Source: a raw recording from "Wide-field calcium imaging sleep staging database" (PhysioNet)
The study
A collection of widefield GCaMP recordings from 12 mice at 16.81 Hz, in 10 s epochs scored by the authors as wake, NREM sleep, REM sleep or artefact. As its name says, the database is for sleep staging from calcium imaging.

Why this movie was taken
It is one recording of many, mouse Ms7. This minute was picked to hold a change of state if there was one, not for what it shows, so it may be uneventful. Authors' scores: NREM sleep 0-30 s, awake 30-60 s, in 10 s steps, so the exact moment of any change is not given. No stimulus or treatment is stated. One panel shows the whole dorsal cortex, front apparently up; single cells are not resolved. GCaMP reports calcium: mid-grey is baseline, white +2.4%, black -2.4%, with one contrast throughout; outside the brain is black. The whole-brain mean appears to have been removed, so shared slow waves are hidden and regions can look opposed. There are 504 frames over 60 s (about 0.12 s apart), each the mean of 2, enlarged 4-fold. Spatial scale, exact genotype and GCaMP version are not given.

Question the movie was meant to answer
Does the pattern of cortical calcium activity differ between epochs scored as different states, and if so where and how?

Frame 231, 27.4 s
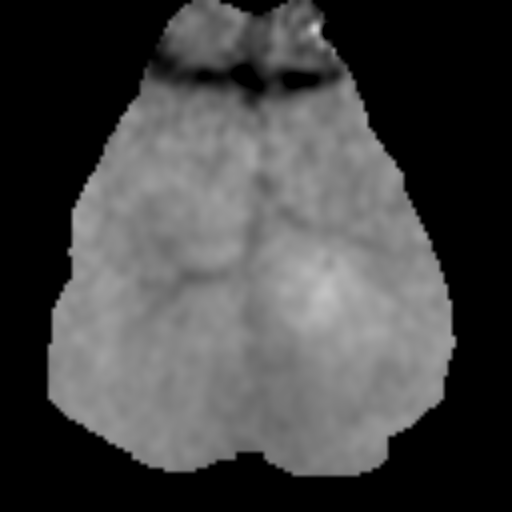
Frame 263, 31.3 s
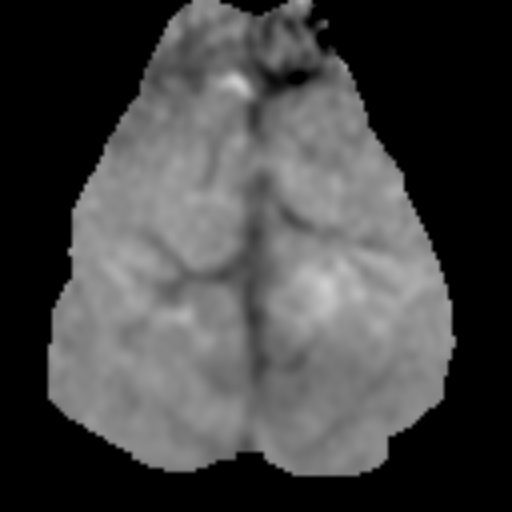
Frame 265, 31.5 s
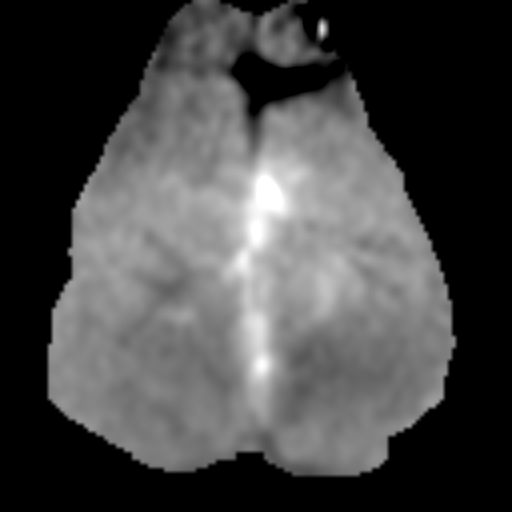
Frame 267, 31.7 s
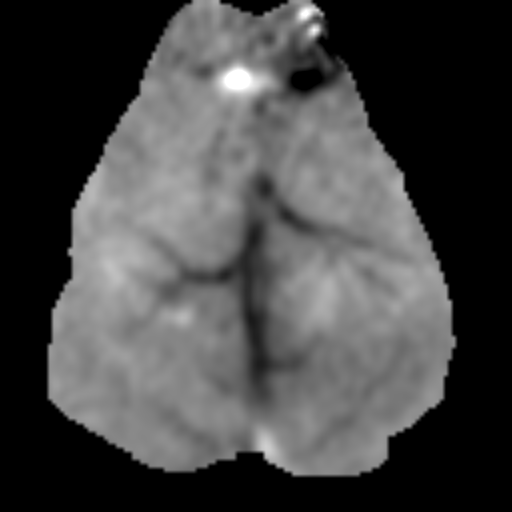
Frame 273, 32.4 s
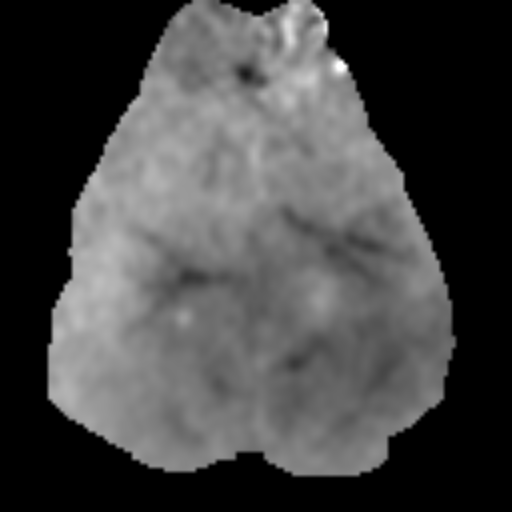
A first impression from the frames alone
A one-sided parietal rise starts about six seconds before the epoch scored awake and gains a mirror focus before the venous jolt. Frames: the pair of matched somatosensory-parietal dips seen at 20.5-22.2 s gives way to a rise in one hemisphere only. It is clear at 25.6 s, compact at 27.3-29.0 s and still present at 37.6 s. A small mirror focus appears from about 29.3 s, before the sinus flips. Inference: cortex may leave sleep locally, starting in a parietal-somatosensory site and recruiting its callosal partner seconds later. Local sleep and wake are known from other work, but a fixed site leading a spontaneous awakening is not explained by the background. Alternatives: one-sided limb or whisker input, a local NREM event, or haemodynamics. The compact patch lies among surface vessels and its slow changes track them. This is one event, scored in 10 s steps.

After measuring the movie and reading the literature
Slow one-sided parietal brightening around a mouse's awakening
In one of four recordings of one mouse, a patch of parietal cortex on one side brightened before an epoch scored as waking, but it rose slowly from much earlier and outlasted the awakening, so a slow blood-related signal (not directly tested) is more likely than cortex waking first.

The tests that would settle this, a haemoglobin channel, EEG/EMG timing, body video and data without mean removal, cannot be run on these movies. What follows rests on one event in one of four Ms7 recordings.

The first reader saw something real. A compact patch of image-right parietal cortex stands about +0.85% from 25 to 30 s while its left counterpart is near zero. Right minus left there is 0.86%, against at most 0.39% over 75 homotopic pairs in any 5 s window before 20 s. It is not motion: the jolt comes at 30.7-31.9 s and image shifts are small.

The proposed timeline does not hold. Relative to its surround, the patch drifts upward from about 14 s and crosses 3 SD at about 18 s. It was already asymmetric during the 'matched dips'. Its contrast peaks at 36 s and persists weakly to 60 s. A faster step at 22-25 s is real and counts against a purely smooth drift. The mirror focus at 29.4 s is small, reached 0.19% at 17 s, and sits beside a darkening vessel where filtering can create a bright border.

Activity at 0.5-3.9 Hz shows no patch-specific change before the jolt. The rise precedes waking in none of the three other Ms7 movies: fc1 is near zero, fc6 is reversed and becomes strongly right-sided only after waking, fc7 has a steady mild right excess without a step. Only fc1 is also NREM-to-wake, so this is weak evidence.

The best explanation, at about 55%, is slow blood-related signal in the fluorescence; this cause is inferred. Blood volume changes greatly between NREM and waking (PMC7758068), and occlusion is uneven over cortex (PMC12119086). The patch brightens as vessels darken (r=-0.89; 90% of random sites between -0.73 and +0.52), but second-to-second coupling is weak, the sign reverses in fc6 and fc7, fc1 shows none, and the fc7 vessel shape does not match. Mean removal could also contribute if done by regression; plain subtraction could not make a left-right difference. Two-frame averaging cannot make a rise lasting seconds, but picking this minute to hold a state change does invite linking the two.

A sustained one-sided sensory or postural response is the main rival. Local awakening stays under 10%. Local arousal in somatosensory cortex during mouse NREM (PMC8291975) and a centro-medial start of arousal activity in people (PMC12459234) are already published. The record says nothing about this patch; the database's own paper was not found.

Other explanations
(a) Genuine one-sided sustained calcium rise from limb, whisker or postural input or partial arousal, about 25%. For: site near hindlimb/trunk-parietal cortex (inferred from position); right-minus-left step at 22-25 s. Against: tens of seconds long, no extra fast activity. No body video or EMG.
(b) Local cortical awakening that leads global waking and recruits its callosal partner, about 7%. For: the order 24 s, 29.4 s, 30.7 s. Against: earlier drift, 0 of 3 other Ms7 awakenings, weak mirror feature beside a vessel, true wake moment unknown, one event.
(c) Infraslow NREM fluctuation unrelated to waking, about 10%. For: slow time course. Against: fc1 parietal foci in NREM are brief and bilateral (5 s right-minus-left at most 0.02% in 0-30 s).
(d) Motion or mean-removal as sole cause, about 3%. The patch precedes the jolt and shift is small. Every frame's mean is essentially fixed (SD 0.005%), so mean removal is real; plain subtraction cannot make a left-right difference, but regression with pixel-specific weights could, and the two cannot be told apart here.

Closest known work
Nearest for the preferred reading: PMC7758068 (passages opened). Same: mouse cortex across NREM, REM and waking; large blood-volume and arteriole changes in sleep that return quickly on waking. Differs: haemoglobin and LFP from bilateral windows, no calcium map, no one-sided pre-wake focus in the passages read. 
PMC12119086 (passages opened): GFP shows spatially uneven haemodynamic occlusion. Differs: awake behaviour, no sleep.
Nearest for the first reader's reading: PMC8291975 (passages opened): local cortical arousals in hindlimb S1 during continuing NREM, more frequent after nerve injury. Differs: LFP, phasic, without waking.
PMC9653484 (passages opened): cortex-wide GCaMP in mouse sleep with global signal regressed out; medial/occipital against anterolateral NREM patterns. Differs: network-scale, no one-sided parietal lead in the passages read.
PMC12459234 (passages opened): in human EEG, low-frequency arousal activity starts in a centro-medial hotspot before NREM awakening. Differs: human EEG.
PMC5401891 (search listing only, not opened): slow-wave motifs toward awakening from anaesthesia.
Left as new: only a single one-sided parietal patch of unknown cause; no new principle.

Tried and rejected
Repeated or spliced frames: none. Motion as cause: jolt later, shift small. Fast-activity signature of local waking: the 0.5-3.9 Hz measure detects the 30-35 s event at every ROI, which includes the jolt, but no patch-specific change before it; it was not validated on a known local calcium event. Direct imprint of the fc7 vessel pattern: not matched, r=0.17. Vessel correlation as proof: rejected. Repetition before other Ms7 awakenings: 0 of 3. An earlier statement of mine that mean removal cannot make a one-sided focus is withdrawn: that holds for subtraction, not regression.

